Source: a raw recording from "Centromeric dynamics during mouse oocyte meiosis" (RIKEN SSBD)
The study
The collection holds confocal time-lapses of mouse oocytes in meiosis, on SUMO, PIAS ligases, Sgo2 and PP2A at centromeres, and on centromeric cohesion.

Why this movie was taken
It is one of eight listed recordings, four with mEGFP-PIAS1 and four with mEGFP-PIAS1(dn), the dominant-negative C350S form of this SUMO ligase; this oocyte expresses the latter. Left: fluorescence, a maximum projection of 10 planes 2.7 µm apart, so depth is lost; green is the fusion, magenta H2B-mCherry (chromosomes). Right: transmitted light, middle plane only. Each field is 30 µm (0.094 µm per pixel), less than a whole oocyte. 105 frames, about 9.46 min apart, run from 0 to 983.4 min; 10 are missing and black. The starting stage is not recorded and no treatment time is given. Whole-field jumps are probably re-centring. Contrast is fixed per channel for this movie alone, images are smoothed (gamma 0.8), and bleaching is uncorrected, so brightness cannot be compared between movies.
Question the movie was meant to answer (inferred): where is PIAS1(dn) over time, and what do the chromosomes do in an oocyte expressing it?

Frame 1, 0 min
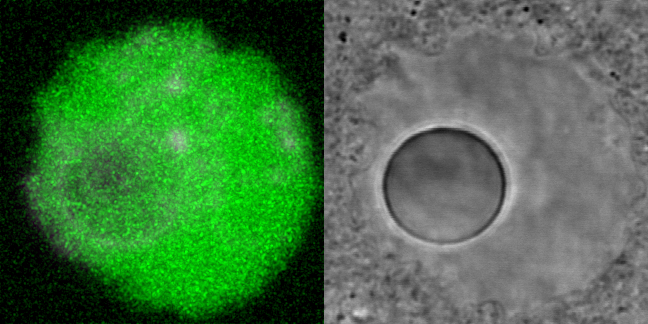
The oocyte is still in prophase I arrest, the germinal vesicle stage: its nucleus is intact, with a smooth nucleoplasm about 27 µm across walled off from granular cytoplasm, and it holds one large nucleolus, roughly 11 µm wide. In mouse oocytes generally, rising CDK1 activity ends this arrest. The nuclear envelope breaks down, the nucleolus disperses, homologous chromosomes condense as bivalents and a spindle aligns them. Separase then cleaves arm cohesin, while Sgo2 and PP2A protect centromeric cohesin until meiosis II.

PIAS1 is an E3 ligase that helps transfer SUMO to nuclear and chromosomal proteins. In other cells the C350S change inactivates the ligase but leaves partner binding intact [PMC3334497], so it could compete with the native enzyme. The movie asks where this form goes and whether chromosomes still condense, align and separate.

For now mEGFP-PIAS1(dn) is confined to the nucleus, dropping sharply at its border, as expected of an imported protein behind a closed envelope. It fills the nucleoplasm and is weaker over the nucleolus, whereas wild-type PIAS1 in sibling oocytes follows the chromatin; the mutation or a higher dose could explain this. H2B-mCherry chromatin is weak but organised: a nearly complete rim surrounds the nucleolus, as in oocytes competent to mature [PMC11503394], with fine threads and two or three dense patches outside it. Individual bivalents are not yet condensed, and no centromeric PIAS1(dn) is resolved.

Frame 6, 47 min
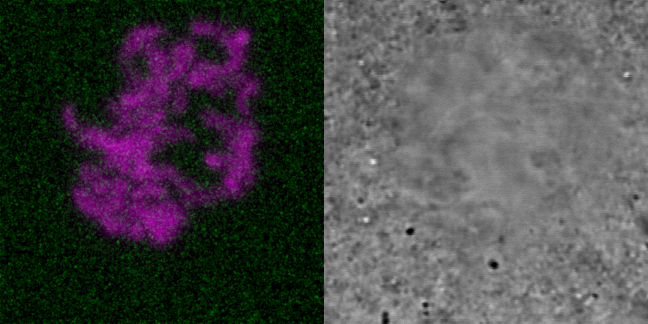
The oocyte has resumed meiosis: its nuclear envelope loses its barrier between 38 and 47 min, most likely driven by CDK1. Condensation begins earlier, inside a closed nucleus. By 28 to 38 min H2B-mCherry chromatin is gathering into strands across the nucleoplasm and around the nucleolus, while PIAS1(dn) stays sharply confined. Within one frame interval the nucleolus and the sharp nuclear border are then lost from view, and PIAS1(dn) falls about tenfold to a faint haze throughout the field.

Escape into the cytoplasm is enough to explain that loss: a typical 75–80 µm mouse oocyte has over twenty times the volume of this nucleus, so degradation need not be invoked. The envelope need not have vanished when it became leaky; in mouse oocytes, lamina structures can outlast breakdown by hours [PMC6164426]. No clear chromosomal or centromeric PIAS1(dn) remains, although weak binding could be hidden in the noise.

The chromatin now forms thick, tangled strands spanning about 18 by 21 µm, not yet separable bivalents. A smooth zone still surrounds them, so cytoplasmic granules have not fully invaded the former nucleus. PIAS1(dn) has not prevented condensation or barrier loss.

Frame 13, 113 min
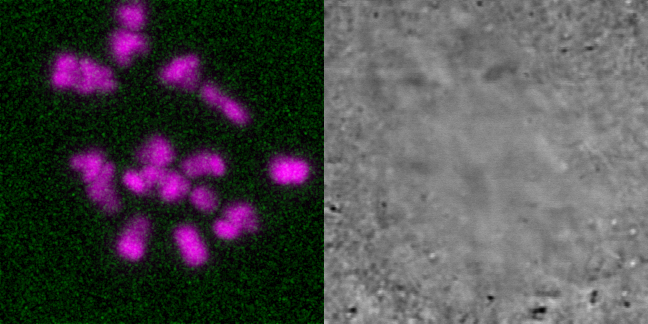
The oocyte is in early prometaphase I, turning its chromatin tangle into separate, compact chromosomes. Strands loosen and thicken by 57 to 66 min; by 95 min most H2B-mCherry chromatin is in discrete rods and blocks, probably bivalents. Condensin-driven compaction and loss of entanglements would explain this, though neither is labelled. About 15 bodies can be distinguished, fewer than the 20 bivalents expected, because some overlap and others may lie outside the field.

The bivalents also spread to about 24 by 25 µm, with no metaphase plate. In mouse oocytes, an early microtubule mass pushes chromosomes outward before alignment; that may be starting here, but the spindle is unlabelled.

A thin, lobed boundary still encloses the bivalents from 66 to 95 min, clearest at 76 min. It is probably residual envelope or lamina that no longer retains PIAS1(dn), as lamina structures can outlast envelope breakdown in mouse oocytes [PMC6164426]. It fades by 113 min, leaving a smooth zone. PIAS1(dn) remains a haze without visible chromosomal enrichment, and bivalents have individualised despite its expression.

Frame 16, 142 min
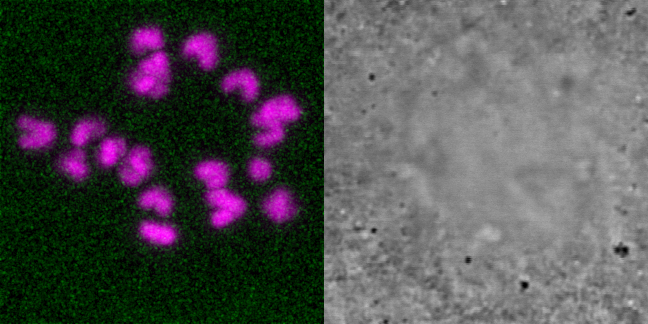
The bivalents are clearing the centre of the former nucleus and arranging themselves around it, which strengthens the earlier idea of an outward push. The central cluster loosens by 123 to 132 min, and its last members have left the middle by 142 min. About 17 distinguishable bodies now form an irregular ring around a gap roughly 9 µm across. Bivalents scattered over a spherical shell would also project into the middle, so the empty centre favours a belt seen roughly end-on. In mouse oocytes, such a prometaphase belt forms around the growing microtubule mass; that is probably happening here, inside the granule-poor zone, but the spindle is unlabelled.

The bivalents also look more compact. One long rod bends from 123 min and is a short hook by 142 min, through further condensation, pulling, or simply tilting in projection. PIAS1(dn) stays a haze without visible centromeric foci, and its expression has not prevented this rearrangement.

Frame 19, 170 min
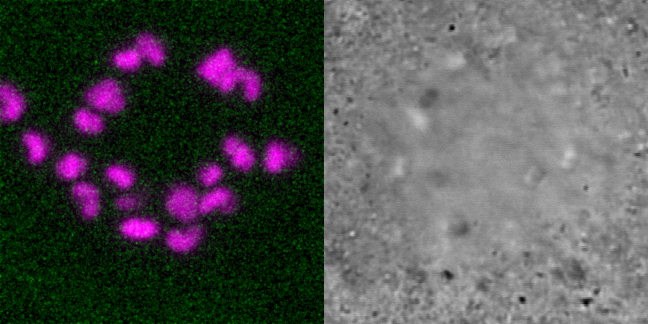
The oocyte is still in prometaphase I, keeping its bivalents in a belt as the central gap widens slightly, to about 10 µm. About 19 H2B-mCherry bodies can now be told apart, close to the 20 bivalents expected, and they show no sign of collecting into a plate.

New support for a belt seen end-on comes from transmitted light: around eight blurred bodies match bivalents around the ring, against two or three at 142 min. Many bivalents therefore probably lie near the same middle plane. A growing spindle mass could hold them there, though it remains unlabelled.

The bivalents also turn and jostle. By 161 min, a C-shaped one has become a straight, two-lobed body, so tilting may explain the earlier hook better than extra condensation. Gaps open along one side of the ring while other bivalents lie outside it, so congression is incomplete. PIAS1(dn) remains a haze without visible foci.

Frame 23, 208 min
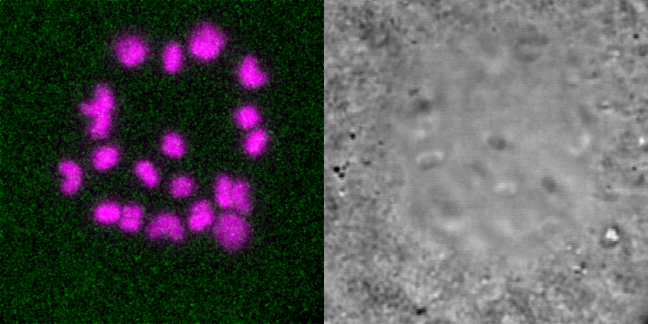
The oocyte is drawing its bivalents into a more compact, rounder group, still in prometaphase I. The outlying bivalents rejoin the others between 170 and 199 min, so the group's long dimension shrinks from about 28 to 20–21 µm, while the dimension across it stays near 20 µm. Such gathering fits microtubules now pulling bivalents toward a common belt, though neither kinetochores nor spindle are labelled.

The centre no longer stays empty: by 189 min three small bivalents lie inside the ring, and they are still there at 208 min. Transmitted light shows bodies matching at least two of them, so they are probably near the middle plane rather than far above or below. They may be crossing the growing spindle, or the whole belt may be tilting. Either way, the simple hollow belt inferred earlier is incomplete.

About 19 bodies remain distinct, with no obvious separation of homologues. PIAS1(dn) remains a haze without visible foci, and its expression has not prevented this gathering.

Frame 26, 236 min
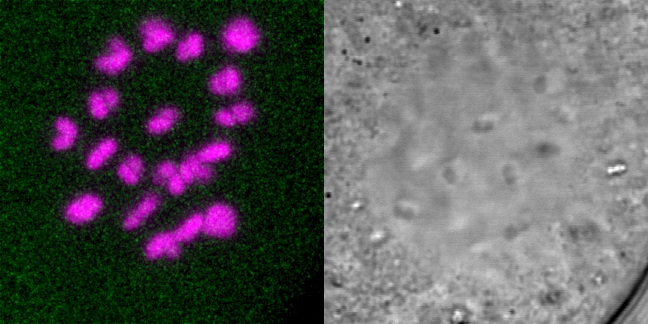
The oocyte is still in prometaphase I, but its bivalents are re-sorting and may be starting to line up with a common spindle axis. By 227 min two of the three inner bivalents have joined one side of the belt, leaving one in the middle, while five others form a separate row beyond that side. Transmitted light shows bodies matching members of both groups near one plane. With the total still about 19, this uneven split is rearrangement, not anaphase.

Several bivalents also turn: by 236 min many long axes point roughly the same way, and the central one changes from round to two-lobed. Kinetochore pulling from opposite sides could orient and stretch them, but rotation or tilt of the whole group would look similar.

At the oocyte's edge, now in view, the PIAS1(dn) haze stops. This shows the haze is mostly signal from the oocyte, supporting escape into the cytoplasm, though autofluorescence may contribute. Chromosomal foci remain absent.

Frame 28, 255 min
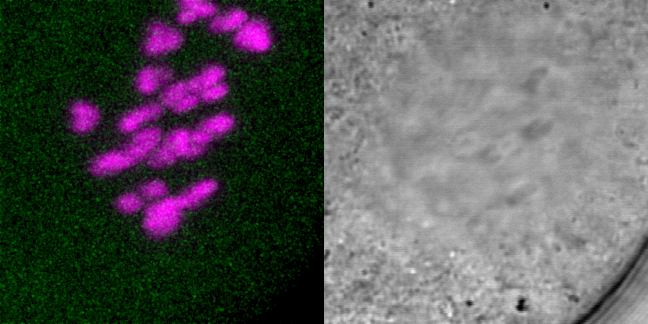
The oocyte's bivalents are now coming under tension along a shared axis, strengthening the earlier hint of a bipolar spindle. Change is modest until 246 min, then abrupt: by 255 min most long axes lie nearly parallel and several bivalents have become longer rods, roughly 5 µm against about 4 µm before. Transmitted light shows slanted bodies with the same orientation, so the alignment is not just overlap in projection.

Opposed kinetochore pulling would stretch bivalents this way, and about 3.5 h after envelope breakdown is a plausible time for spindle bipolarisation in mouse oocytes. The main group also narrows along that axis, from about 19 to 13 µm, as the inner gap closes. Tipping of an end-on belt toward side view could explain much of this narrowing and lengthening.

Congression is incomplete: one two-lobed bivalent lies well to the side, and an arc at the opposite end is partly outside the field. Homologues have not visibly separated into two sets, and PIAS1(dn) remains a haze.

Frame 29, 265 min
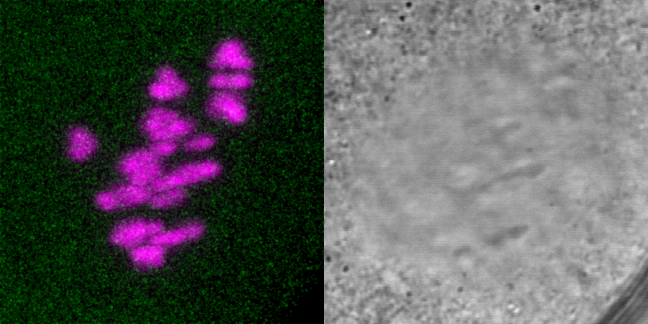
The oocyte is consolidating bipolar alignment. Almost all its bivalents now form one elongated group, about 22 µm long and 14 µm wide, with most rods lying parallel across it. The gap between the far arc and the main group narrows, so a belt turning to side view remains a good explanation, with congression as a second contributor.

Tension is best supported by one slender H2B-mCherry body, about 6–7 µm long, which transmitted light shows as a continuous streak in the middle plane. Opposed kinetochore pulling could stretch a single bivalent this far, but two neighbours lying end to end could look the same.

Alignment is still incomplete. Three bivalents at one end sit several micrometres to one side, probably nearer one spindle pole. The outlier on the opposite side has not approached the group and loses its two-lobed outline, perhaps by turning, so it shows no clear sign of being stretched. Anaphase has not begun, and PIAS1(dn) shows no foci.

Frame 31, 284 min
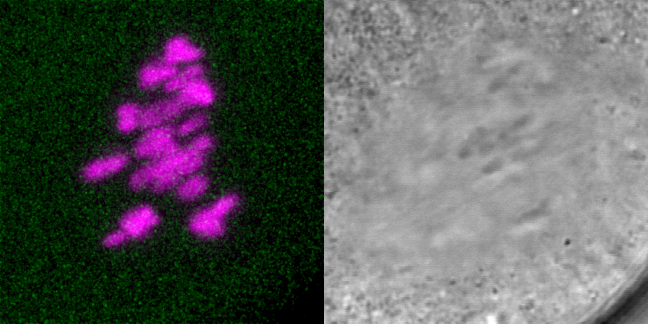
The oocyte is congressing its outlying bivalents, a further sign that its spindle is now bipolar. The three displaced bivalents at one end join the main group by 274 min, and the lone outlier crosses a gap of about 4 µm until it appears to touch the group by 284 min. Kinetochore pulling and chromosome-bound motors probably drive this, though rotation could bring them closer in projection. The former outlier's two lobes lie across the common axis, so it may not yet be bi-oriented.

Alignment is being lost elsewhere as it is gained here. One rod, about 5 µm long, slips out toward one presumed pole by 284 min, and bivalents at the other end split into two clusters roughly 3 µm apart. Unstable attachments could allow such excursions. Premature homologue separation cannot be excluded in those clusters, but with most bivalents still in the central group, this is not anaphase. PIAS1(dn) remains a haze without visible foci.

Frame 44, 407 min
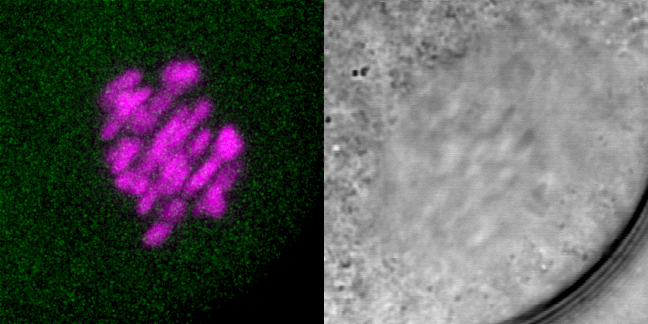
The oocyte has tried to align its bivalents, partly lost order, and aligned them again, while PIAS1(dn) remains a haze without foci. At 303 min rods lie parallel, but by 340 min the group loosens, with bivalents displaced on both sides and several rods bent or askew. From 369 to 407 min the stragglers join in turn, giving a compact group about 18 µm long. Attachments being made, lost and corrected could cause this, though tilting may contribute. The two clusters suspected of early homologue separation did not move steadily apart, which weakens that reading.

Many rods are again parallel, now turned about 20° from their 284 min direction, so the presumed spindle has probably rotated. Bivalents remain staggered along that axis, so there is no tight metaphase plate or anaphase about 6 h after envelope breakdown.

The group also nears the cortex, from roughly 19 to 14 µm. Actin-driven spindle migration could explain this, but it usually leads with a pole, whereas this spindle lies nearly parallel to the edge; oocyte rotation is another possibility.

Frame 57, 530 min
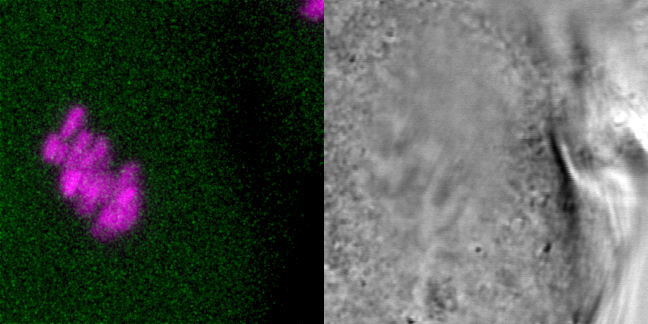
The oocyte has completed anaphase I between 511 and 530 min, about 8 h after envelope breakdown, and is extruding a first polar body. One compact chromosome set, about 12 by 7 µm, remains. A second H2B-mCherry mass lies at least 25 µm away along the former rod axis, across a gap in the PIAS1(dn) haze that matches a cleft in transmitted light. Separase cleavage of arm cohesin would release the homologues. The retained bodies are shorter than the stretched rods, as expected of dyads.

Before this, bivalents stayed parallel and under tension, many 6 µm or longer. Faint striations beside them, probably spindle fibres, support a bipolar spindle. No tight plate formed: a cluster was still displaced at 511 min, so anaphase probably began with imperfect alignment, which a misaligned bivalent does not prevent in mouse oocytes [PMC3898714].

Extrusion along the rod axis makes pole-first approach to an unseen cortex likely, despite the earlier parallel edge. No lagging chromosomes are visible, but equal segregation cannot be checked. PIAS1(dn) shows no foci, whereas in one wild-type PIAS1 oocyte of the series bright foci stand on the bivalents by 511 min. The PIAS1(dn) haze has slowly brightened, to about 1.7 times its level just after envelope breakdown, probably through continued synthesis.

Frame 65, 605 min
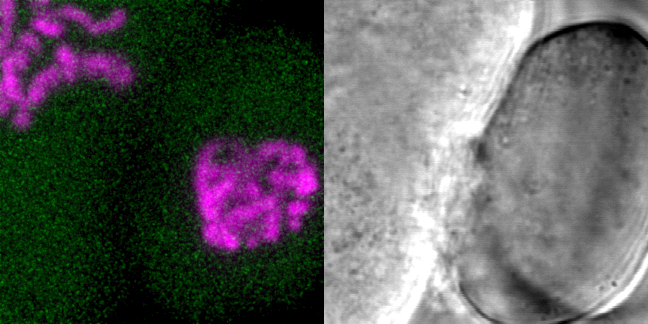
The oocyte has pinched off its first polar body and is now probably entering meiosis II. At 605 min a rounded cell at least 17 by 28 µm sits against it, with its own boundary in transmitted light and its own PIAS1(dn) haze, separated from the oocyte's haze by a darker band. From 596 min the field follows the polar body's chromosomes, with the oocyte's only partly in view.

The oocyte is also turning: the line from its chromosomes to the polar body swings by about 85° in the plane between 530 and 577 min. Its set changes from a bar to a ring with a small central hole by 539 min, so part of this change is probably the set tipping toward end view. Real compaction may contribute as the set shrinks to 7 by 9.5 µm at 558 min. It loosens into a crescent by 577 min, and by 605 min spreads into strands, some about 10 µm long. Dyads chained end to end during prometaphase II would explain these; partial decondensation is possible. The polar body's chromatin opens from a ring into a lattice about 11 µm across.

PIAS1(dn), nuclear in prophase, does not reaccumulate around either set, arguing against an import-competent nucleus. No centromeric foci appear.

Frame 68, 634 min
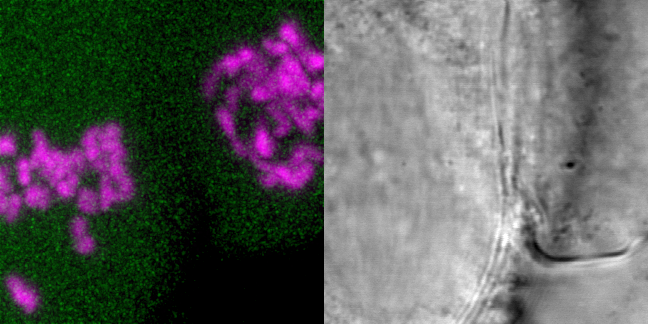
The oocyte is probably in prometaphase II, with its dyads now individual. The strands seen at 605 min resolve by 624 min into many compact bodies about 2 µm across, which supports chained dyads over lasting decondensation. Several are two-lobed, as paired sisters would be, but this resolution cannot exclude single chromatids.

By 634 min the visible dyads gather into a broad band roughly 12 by 9 µm, cut off by the field, so spindle microtubules may be starting to congress them. The oocyte and its polar body also turn together, by about 50° in the plane since 605 min, so a change of view could account for some of this gathering. Alignment is incomplete: a two-lobed body sits just outside the band, and a rod about 4 µm long lies some 5 µm away. The rod was not seen there at 624 min, so it has either left the group or come into view as the set turned.

In the polar body, chromatin opens further, from about 11 to 16 µm long, into a hollow cage of thin strands and dense clumps. Such spreading could reflect disordered microtubule pushing or partial decondensation. PIAS1(dn) remains diffuse in both cells, without visible foci or nuclear accumulation.

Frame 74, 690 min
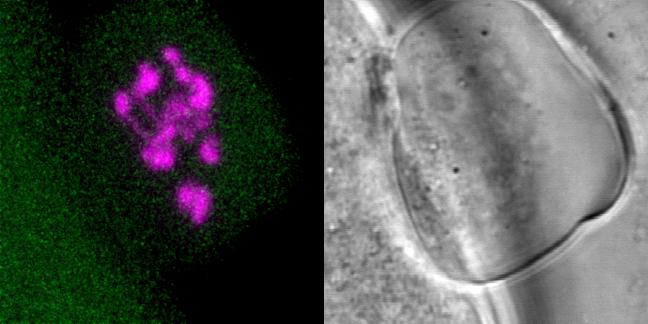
The oocyte has probably reached metaphase II, or come close to it. By 643 min its dyads form one compact band about 13 by 6 µm with no stragglers visible, so the two outliers have probably joined, although the oocyte is still turning and a more side-on view could sharpen the band. Bipolar pulling would explain this. A smooth, granule-poor zone extends about 10 µm from the band's polar-body-facing side, faintly striated and narrowing away from the chromosomes, as half a spindle would. Since one end of the band points toward the cortex, this presumed spindle lies along the cortex, as is usual in mouse eggs; its other half is largely out of view. The set leaves view after 662 min, so stable arrest cannot be judged.

The polar body is not organising a plate. Its chromatin cage collapses into thick clumps joined by faint strands, about 10 by 11 µm, while a two-lobed clump is detached by 652 min and remains apart at 690 min. Disordered microtubules or early degeneration could cause this.

PIAS1(dn) haze is weaker in the polar body than in the oocyte, perhaps through depth or concentration, and shows no foci. The oocyte's haze keeps brightening, to over twice its level just after envelope breakdown, fitting continued synthesis.

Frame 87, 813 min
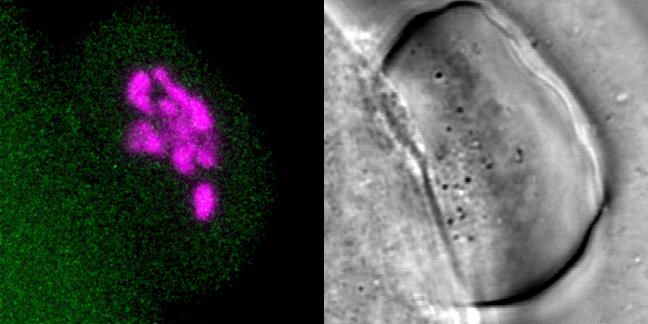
The polar body's chromatin is settling into fewer, thicker clumps rather than organising for division, and the cell remains intact. Until 756 min the faint strands beneath one upper clump disappear, neighbouring clumps close up into thicker bodies, and one side becomes an almost continuous bar about 7 µm long. Rearrangement continues to about 785 min, when a clump on the oocyte side swings apart from its lower neighbour and the whole group shortens slightly, from about 17 to 16 µm. From then to 813 min little changes. Such slow, unpaired shifts suggest little organised spindle pulling and fit chromosomes sticking together, possibly early degeneration, though no fragmentation is visible.

The detached clump stays apart. It goes from two-lobed to a single oval between 728 and 785 min, narrowing from about 3 to 2.3 µm at an unchanged length of 3.8 µm; tilting could explain this as well as compaction, and no paired daughters separate from it.

The polar body also flattens against the oocyte along a straighter contact face, perhaps pressed by the zona pellucida. Its PIAS1(dn) haze persists without chromosomal foci or nuclear accumulation, so there is no sign of gross leakage or a re-formed, importing nucleus. The oocyte's chromosomes stay out of view, so its metaphase II arrest remains untested.

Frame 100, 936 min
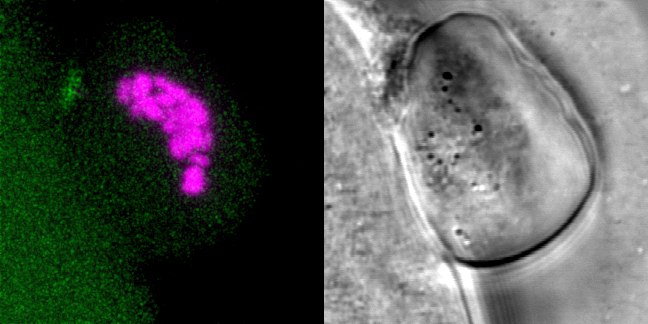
The polar body is shrinking and packing its chromatin together, which strengthens the case for early degeneration over renewed division. The cell shortens from about 28 to 23 µm, and its face against the oocyte changes from nearly straight to outwardly bowed. The PIAS1(dn) haze contracts too, so a focal shift alone is unlikely, though rotation or relaxed compression could contribute. The membrane still looks continuous.

The H2B-mCherry clumps close up gradually, from about 16 to 13 µm long overall, into a curved bar. Contacts between them are not permanent. The oocyte-side clump meets the rest by 898 to 917 min, parts again along a clear cleft at 927 min, and lies against it once more at 936 min. The detached clump likewise seems joined by a small body at 917 and 936 min but stands apart at 927 min. Overlap in projection as the cell turns, or loose touching, explains such brief changes better than fusion. No paired sets separate.

A PIAS1(dn)-channel patch, faint by about 842 min and clear by 870 to 898 min, brightens beside granular material between the cells. Lacking H2B, it is not chromosomal; trapped cytoplasm, a midbody remnant or autofluorescent debris could explain it.

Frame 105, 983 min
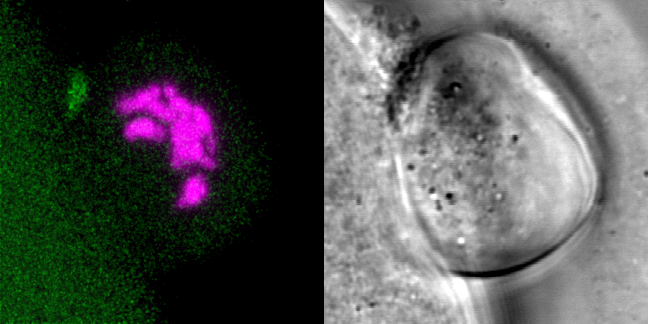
The polar body's chromatin keeps shifting without packing further or dividing. Its overall length stays near 13 µm, but the cleft in the oocyte-side arm, already open once at 927 min, is open again at 946 min and widens, and by 983 min a lobe about 4 by 2 µm lies almost free. The small body near the outlying clump stays with the main mass, leaving a gap, so the link at 936 min was probably only contact. Rotation or residual microtubule movement could explain this; these uneven pieces do not form two separating sets, so it is not anaphase.

The cell shortens only slightly, and with its outline continuous and its PIAS1(dn) haze retained, degeneration remains unproven.

As the recording ends, PIAS1(dn) has gone from nuclear to diffuse without resolved centromeric foci, unlike wild-type PIAS1, which forms chromosomal foci late in two sibling oocytes. Its expression allowed the first division. Segregation accuracy and the oocyte's metaphase II arrest remain untested.

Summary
A mouse oocyte divides by dismantling its nucleus, condensing bivalents and letting a spindle separate homologues. At 0 min this oocyte was in prophase I, holding PIAS1(dn) in its nucleus. Chromatin condensed by 28–38 min. The envelope then lost its barrier by 47 min, probably under CDK1, though a remnant was visible to 95 min, and PIAS1(dn) became a cytoplasmic haze that slowly brightened. Bivalents individualised by about 95–113 min and formed a belt around an empty centre (142–170 min), probably around growing microtubules. From 255 min they lay parallel and stretched, as bipolar pulling would produce. Alignment was gained, partly lost and regained until 407 min, and a cluster was still displaced at 511 min. Anaphase I was complete by 530 min and a polar body was cut off by 605 min. The oocyte's chromatin spread into strands, resolved into probable dyads and formed a compact band by 643 min, probably near metaphase II. It left view after 662 min. The polar body's chromatin clumped without forming a plate.

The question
The movie answers this partly. PIAS1(dn) is nuclear and weaker over the nucleolus at 0 min, then diffuse from 47 min, with signal over chromosomes no higher than around them (ratio 0.9–1.1, 142–643 min). In three wild-type PIAS1 oocytes of the series, the protein follows chromatin in the nucleus and later enriches on chromosomes; in two, foci reach 5–10 times the cytoplasm after about 510 min. Foci that strong would show here, and two other PIAS1(dn) oocytes lack them too, so retention at these sites probably needs the intact ligase domain. Weak binding is not excluded, nor is a dose effect. Chromosomes condense, individualise, orient and separate (47, 113, 255 and 530 min), so this expression level did not block meiosis I. One of three PIAS1(dn) oocytes and two of three wild-type ones viewed still had undivided bivalents near the end, so delay cannot be blamed on the mutant. Segregation accuracy and, in this oocyte, metaphase II arrest are untested.

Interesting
1. Bivalents left the aligned group between 284 and 340 min, and anaphase followed with a cluster displaced at 511 min. This could mean unstable attachments and a permissive checkpoint, as known in mouse oocytes [PMC3898714], or an effect of PIAS1(dn). The displacement is fairly sure, the cause is not. Track kinetochores, microtubules and Mad2 in both PIAS1 forms, then count chromosomes in eggs.

2. The oocyte's and polar body's chromatin diverged: by 634–643 min one set formed a band, while the other opened into a cage and later clumped. The polar body may lack an organised spindle or be degenerating. The difference is clear, but degeneration is uncertain. Label tubulin and use caspase and membrane-integrity dyes.

3. A patch in the PIAS1(dn) channel, lacking H2B, appeared between the cells from about 842 min, brightened and persisted at 983 min. It could be a midbody remnant, trapped cytoplasm or autofluorescence. Its presence is sure, its identity is not. Image uninjected oocytes and stain midbody proteins.

